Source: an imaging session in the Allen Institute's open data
# A still image passes from one set of cortical neurons to another

A mouse runs in front of a screen of motionless stripes. Every nine seconds or so the stripes turn through a right angle. Averaged over its neurons, the primary visual cortex (V1) does what one would expect: it gives a short burst and then settles to a level hum.

In this mouse the hum concealed a change of cast. The neurons that announced the new stripes faded within a second or two. Another quarter of the population grew steadily more active, and stayed active for as long as the stripes remained. Meanwhile the cortex still held a reversed trace of the stripes that had gone, much like a negative afterimage. One guess is that this trace is the reason the late cells are late.

## The circuit and the experiment

V1 receives the retinal image by way of the thalamus. Many of its neurons prefer edges of one orientation, and some also need the light and dark sides of the edge in particular places. Most experiments use brief or moving patterns. This one shows what the circuit does when a picture simply stays.

The mouse was a five-month-old female whose neurons, excitatory and inhibitory alike, made the calcium indicator jGCaMP8s, confined to the cell body. She ran on a disc with her head fixed. A two-photon microscope followed 3,290 neurons about 11 times a second in a column 400 µm wide, at eight depths from 35 to 305 µm. Activity is given as the percentage by which a cell's fluorescence exceeds its baseline.

She was in the first stage of learning a change-detection task (Groblewski et al., 2020), in which a lick within a second of a change earns water. There were four gratings: vertical, horizontal, and the negative of each, with black and white swapped. Which pair was vertical is assumed from the usual labelling convention. Each grating directly replaced one at right angles to it. The hour held 342 complete showings, lasting 7 to 35 seconds. Five minutes of grey screen came before and after, and ten repeats of a short film closed the session.

The mouse ran for 86% of the task and earned water on only 39 of 314 chances. The other 28 changes came with a free drop. No pupil or eye measurements were available. All measurements below come from this one session.

## Onset cells hand the image to slow cells

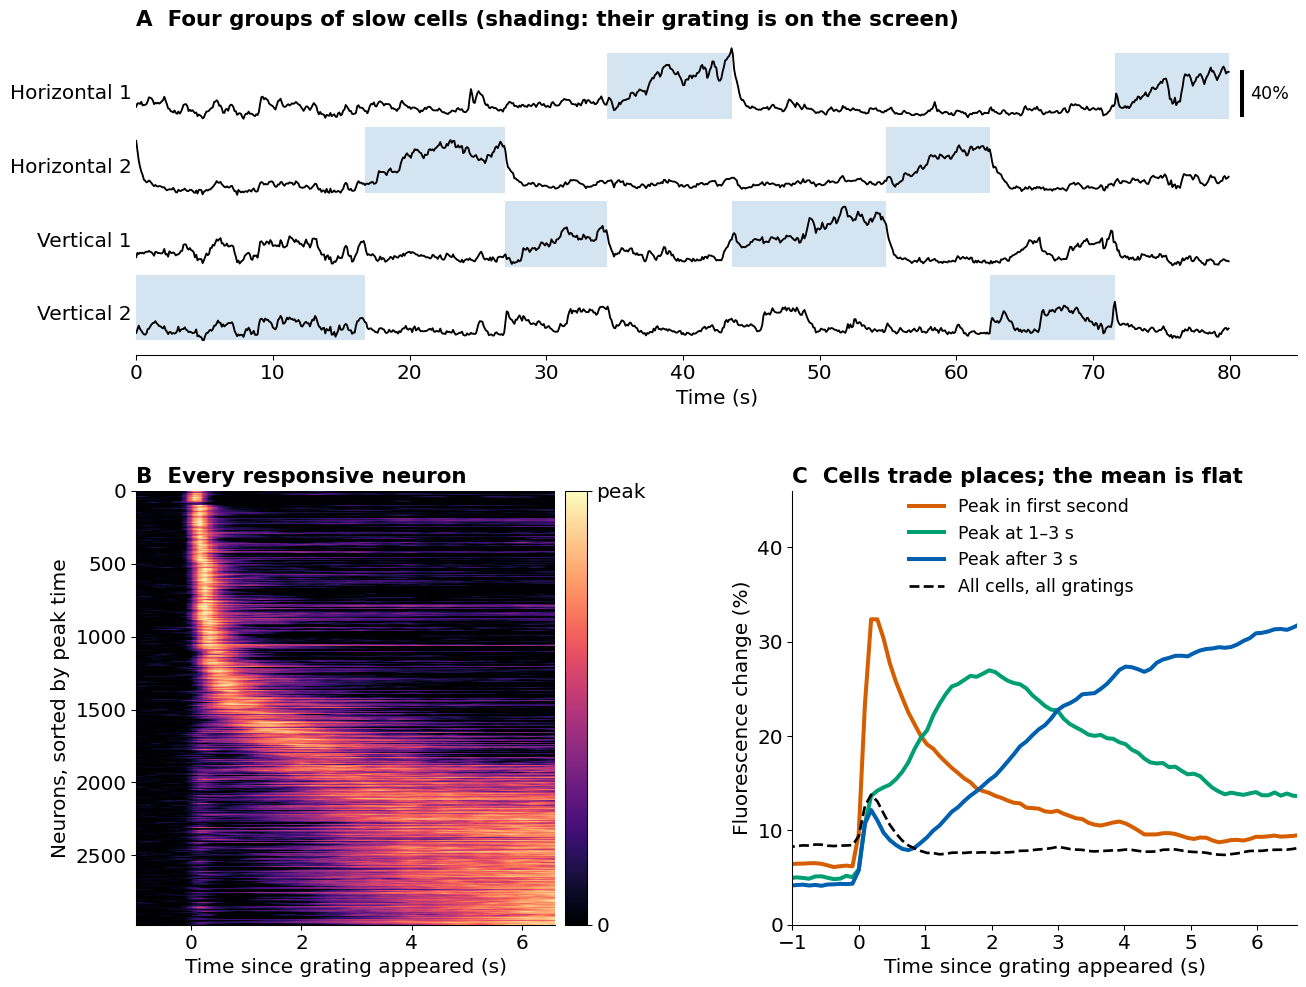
Nine neurons in ten responded to at least one grating, and 64% did so with a rise of more than 10%. They differed widely in when they responded. Onset cells, 37% of all neurons, peaked about 0.2 seconds after their preferred grating appeared and had lost half their response by 0.9 seconds. Slow cells, 26% of all neurons, peaked after three seconds or more. These are the two ends of a continuum, with other cells peaking in between (panels B and C, where cells were sorted on half the showings and are drawn from the other half).

Slow cells stood at 4% before their grating appeared. After a small blip they were at 7%, and by five to six seconds they had reached 31%. The typical cell took 2.4 seconds to get halfway. Each had its own repeatable delay, with the middle half of cells lying between 1.5 and 3.2 seconds. The climb is visible in single showings, most clearly for horizontal stripes (panel A), and it hardly tired: in the 21 longest showings, slow cells were still at 29% as the twentieth second ended.

Falling and rising cells almost exactly cancelled. The population mean was 7.6% in the second second and 7.8% around the sixth. Yet of the tenth of neurons most strongly driven at onset, only 35% were still in the top tenth at five to six seconds. When early was compared with early, or late with late, 81% were.

The handover lost no information about the grating. Activity identified which of the four was present in 92% of showings at onset and 96% late, although a reading rule fitted to the onset pattern managed only 61% on the late one. The changing cast also revealed how long the grating had been there, typically to within 0.4 seconds over the first six and a half. The level mean suggests that shared inhibition holds total activity constant while different cells win a share of it. That is an interpretation, since inhibitory cells could not be told apart here.

## The climb is a visual response

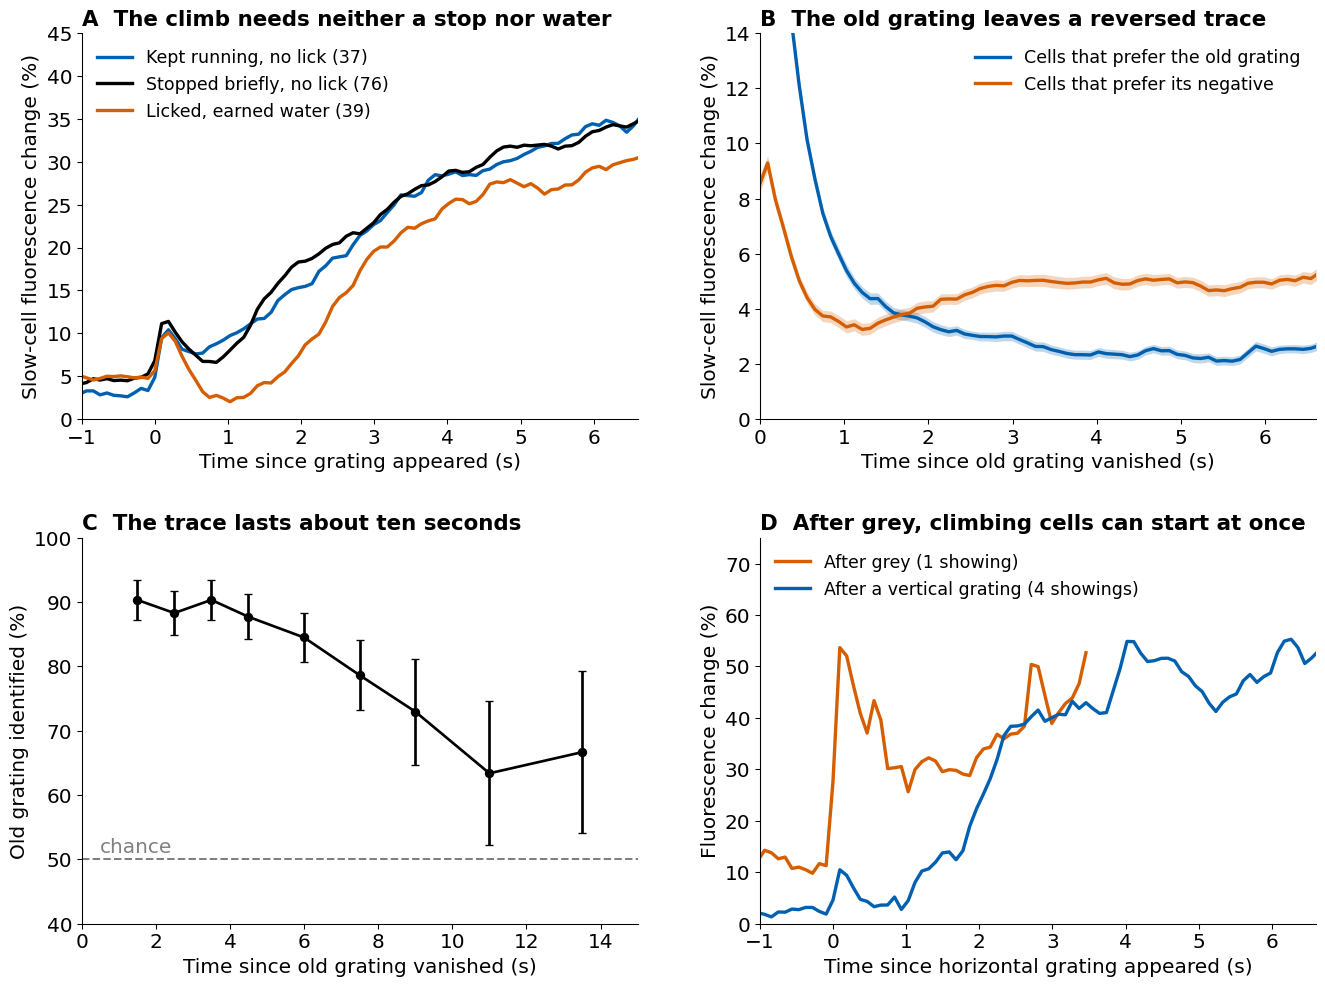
A signal that rises over seconds could be calcium piling up, the animal picking up speed, or a growing expectation of water. None of these fits well.

Slow cells were quick to switch off. When their grating vanished they lost half their signal in 0.24 seconds, ten times faster than they had gained it. Allowing for the indicator's lag shortened the half-rise to about 1.6 seconds but did not remove it. The climb was present in the raw fluorescence of the cell bodies and absent from the tissue around them.

The mouse often paused at a change, but the cells did not need the pause (panel A). They reached 32% with a half-rise of 2.3 seconds when she ran straight through, and 32% with a half-rise of 2.2 seconds when she stopped briefly and went on. Behaviour did adjust the response. Stopping to drink delayed the climb by about half a second, and when she was nearly still late in a showing the cells reached only 20%.

Expectation of water is a poor explanation too. The cells climbed just as high late in the session, when she had all but stopped working, and each group climbed for its own grating although all four paid equally.

## The vanished grating lingers as a negative

Any grating could follow either of two predecessors, which were negatives of each other. The cortex showed which it had been. Six seconds after the old grating had gone, population activity identified it in 85% of showings, where guessing gives 50%. At eight to ten seconds the figure was 73%. Beyond that it was about 65%, and too few showings lasted so long to be sure of it (panel C). Running speed carried no such information.

The trace had the opposite sign to the original response, so it cannot be leftover calcium. Within two seconds, slow cells that preferred the old grating had dropped below those that preferred its negative (panel B). At five to six seconds the two groups stood at 2.4% and 5.0%. Nor was the trace confined to cells that had tired themselves out. Neurons that had been about equally active under the two predecessors identified the old grating in 86% of showings.

The past also shaped the burst at the change. In 41% of onset cells, the response to the preferred grating depended on which grating it replaced. Across onset cells, activity reached 42% after the more effective predecessor and 24% after the other. These cells report a particular transition as much as a particular picture.

The probable mechanism is adaptation at each point of the image. Pathways that have faced a bright stripe for seconds respond to its removal as if to darkness. Retinal ganglion cells are known to give such rebounds, and human experiments suggest that cortex adds to the resulting afterimage (Dong et al., 2017). This recording cannot say where the trace arises, or whether the mouse sees it.

## Slow cells may be held back by the afterimage

Slow cells were not sluggish by nature. During the film their responses rose and fell as quickly as those of onset cells, on a time scale of 0.68 seconds against 0.65.

One moment in the session hints at what delays them. The very first grating appeared from grey, with no predecessor. A group of 124 cells climbed slowly to that same grating on its next several showings. On the first showing they jumped from 12% to 39% within the first second. On four later showings that followed a vertical grating, they went only from 2% to 5% in that time (panel D). The jump was carried by a minority: 48 of these cells rose sharply after grey, against 12 to 23 on the later occasions.

They were not, for the most part, the cells one would expect. The slow cells that preferred this grating over the whole hour went only from 7% to 11%, while those that preferred its negative jumped from 14% to 35%. Her eyes may have been pointing elsewhere at the start, so that the stripes fell differently on the retina.

My guess is that, just after a change, the cortex receives the new stripes overlaid on a negative of the old ones, in effect a plaid. Many V1 neurons are known to be suppressed by a second pattern crossing their preferred one. Such cells would stay quiet until the afterimage faded, and then emerge.

The evidence is thin. It rests on one showing, whose novelty may itself have roused the cortex: the whole population rose by 10 percentage points in that first second, against 2 at a typical change. The delay was also no longer after a long predecessor than after a short one (2.4 against 2.3 seconds), though seven seconds may already saturate the adaptation. And there is a good rival. After a simple rise in contrast, as many mouse V1 pyramidal cells gain strength as lose it, over three to four seconds, according to the balance of two kinds of inhibitory interneuron (Heintz et al., 2022). Both mechanisms could contribute. A few seconds of grey between gratings would separate them.

## The cells know where the stripes lie, but stopping scrambles vertical ones

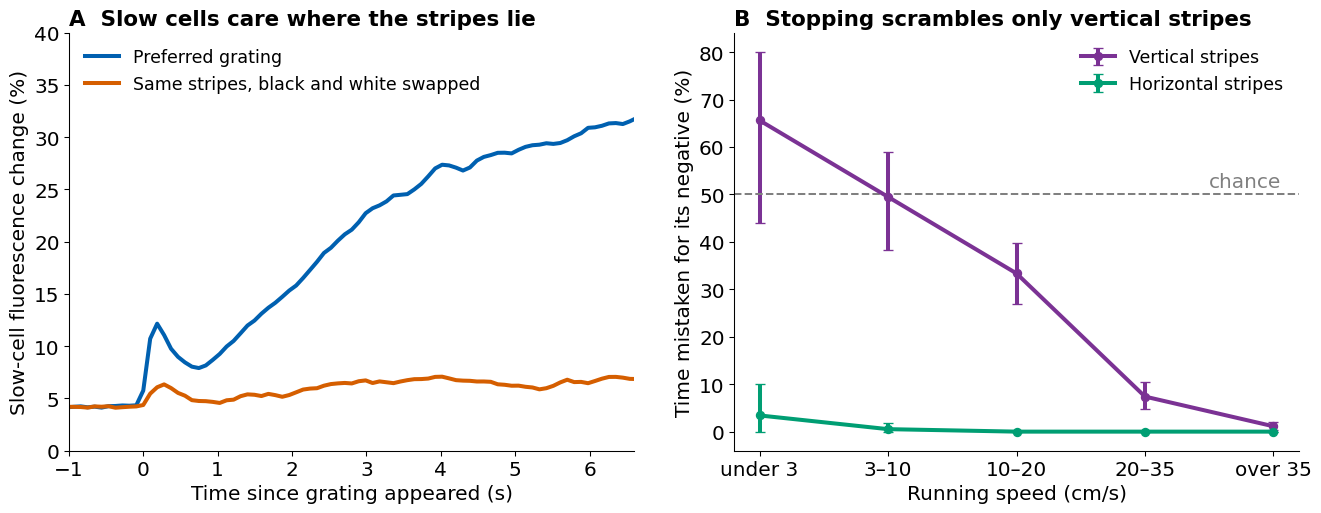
A grating and its negative share an orientation and mean the same thing in the task, yet they engaged largely different neurons. Among slow cells, 87% distinguished the two, and the negative drew only 9% of the preferred response (panel A). Onset cells were less strict: 62% distinguished them, and the negative drew 22%. This is how classical simple cells behave, with separate regions that prefer light and dark. The preferences were finely intermingled. Cells lying within 50 µm of each other across the cortical surface agreed half the time, as chance predicts.

This code had an unexpected weakness (panel B). While the mouse ran faster than 20 cm/s, the population pattern for a vertical grating resembled that of its negative only 4% of the time. At 10 to 20 cm/s it did so a third of the time, and while she stood still 66% of the time, no better than guessing. Horizontal gratings were almost immune, with no errors during running and 3% at rest. The cortex had not stopped seeing, for it still told vertical from horizontal more than 99% of the time at rest.

A general drop in arousal, or movement of the brain under the microscope, should harm both orientations. A sideways shift of the eyes would harm only one, because it slides vertical stripes across the retina and leaves horizontal stripes where they were. Head-fixed mice are known to move their eyes mainly horizontally (Meyer et al., 2020). The likely reading is that this mouse held a consistent gaze while running fast and let it shift as she slowed. If so, part of what looks like an effect of locomotion on these neurons is a change in what they were looking at.

These error rates leave out the first ten minutes, when the code was still settling for both orientations. The pattern separating a grating from its negative in the first five minutes bore little resemblance to the final one, but correlated with it at 0.7 by minutes 10 to 20. The focal planes moved by 3 µm or less over the session. A slow change in eye position is again plausible, but unmeasured, and this one would have to include a vertical shift.

## The cortex signals changes that the mouse lets pass

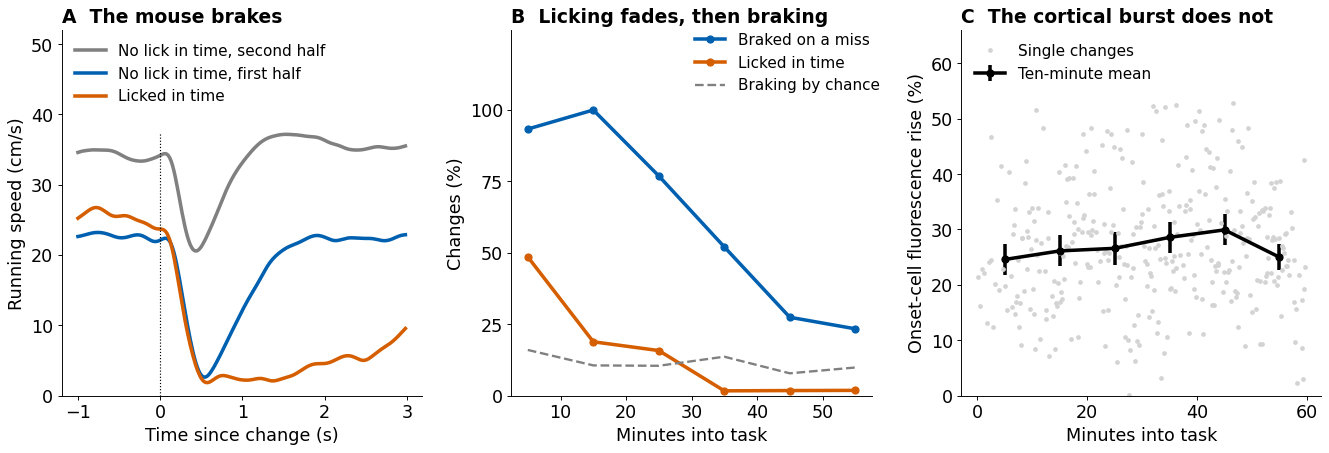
Judged by her licks, this mouse noticed little. She answered 49% of changes in the first ten minutes and 2% in the second half hour. Her legs tell a different story. In the first half hour she cut her speed by more than half on 79 of the 89 missed changes that found her running, compared with 12% of random moments. Braking began about 0.17 seconds after the change, well ahead of the typical successful lick at 0.75 seconds. Its first half second looked the same whether or not a lick followed (panel A). Most early misses were therefore changes her brain had registered, although so quick a brake may be a reflex rather than a decision.

Braking outlasted licking but faded too, to 34% of misses in the second half hour (panel B), when she still slowed by about 13 cm/s on average. She ran faster by then, but the decline held at matched speeds. Her interest in water went later than her answers did. Between minutes 30 and 40, when she had almost stopped licking at changes, she collected all six free drops within about a second. Of the last nine she collected only one promptly.

The cortical burst followed neither decline (panel C). Onset cells rose by 26% in the first half hour and 28% in the second. Within the first half hour they rose by 27% on hits and 26% on misses. The population pattern did not predict a lick in the second before the change or in the first 0.6 seconds after it, although with so few hits a small signal could be missed. Larger bursts went at most weakly with harder braking (correlation about 0.1). At this stage of learning, V1 seems to deliver much the same report whether or not she answers, and circuits further on probably determine whether it is acted upon.

## Before an unprompted lick, the cortex quietens

The mouse also licked when nothing had changed. One might expect these licks to follow a spurious burst in V1, a change falsely seen. The opposite happened. In the half second before 70 such bouts in the first half hour, 62 neurons reliably lost activity and only 7 gained it. The population mean fell by 1.3 percentage points.

She was slowing from about 20 to 9 cm/s at the same time, and the dip was absent before 42 later spout contacts made at full speed, some of which may not have been true licks. Slowing probably explains only part of it. Equal slowdowns without a lick brought a dip about half as large. Just after the tongue touched the spout the gap was clearer, with a fall of 3 points against 1. The remainder could be a signal tied to licking, or a slight movement of the brain under the microscope.

Running itself was a widespread but mild influence. Beyond their responses to the gratings, 30% of neurons rose with speed and 22% fell, but only 8% had a correlation stronger than 0.2.

## Slow cells lie deeper, and unresponsive cells near the surface

The share of neurons responding to gratings rose from 74% in the top two planes (35 and 65 µm) to 98% in the bottom two (266 and 305 µm). Slow cells rose from 15% to 35%, whereas onset cells rose only from 28% to 38%. Responses to the film became about three times as repeatable, with correlations between repeats rising from 0.13 to 0.38. The gradients remained among cells with similar measurement noise. A similar increase in responsiveness from upper layer 2 to layer 4 has been found with a calcium dye (O'Herron et al., 2020). Closeness to thalamic input is one explanation. A different mix of cells is another, since the top planes may include layer 1, whose neurons are inhibitory. The layer boundaries here are uncertain.

Only about 1% of neurons responded neither to a grating nor to the film, and four in five of them lay in the top two planes. Most still produced clear calcium transients, and they were no more tied to running than other cells. They may simply prefer things that were not shown. The figure is a lower bound, because wholly silent cells may escape detection, and 8% of all neurons responded at most weakly to both kinds of stimulus.

The slow cells carry a lesson about such counts. About half of them gave less than a tenth of their eventual response during the first second of their preferred grating. Had the stripes turned every second, many of these neurons might have been listed as indifferent to them.

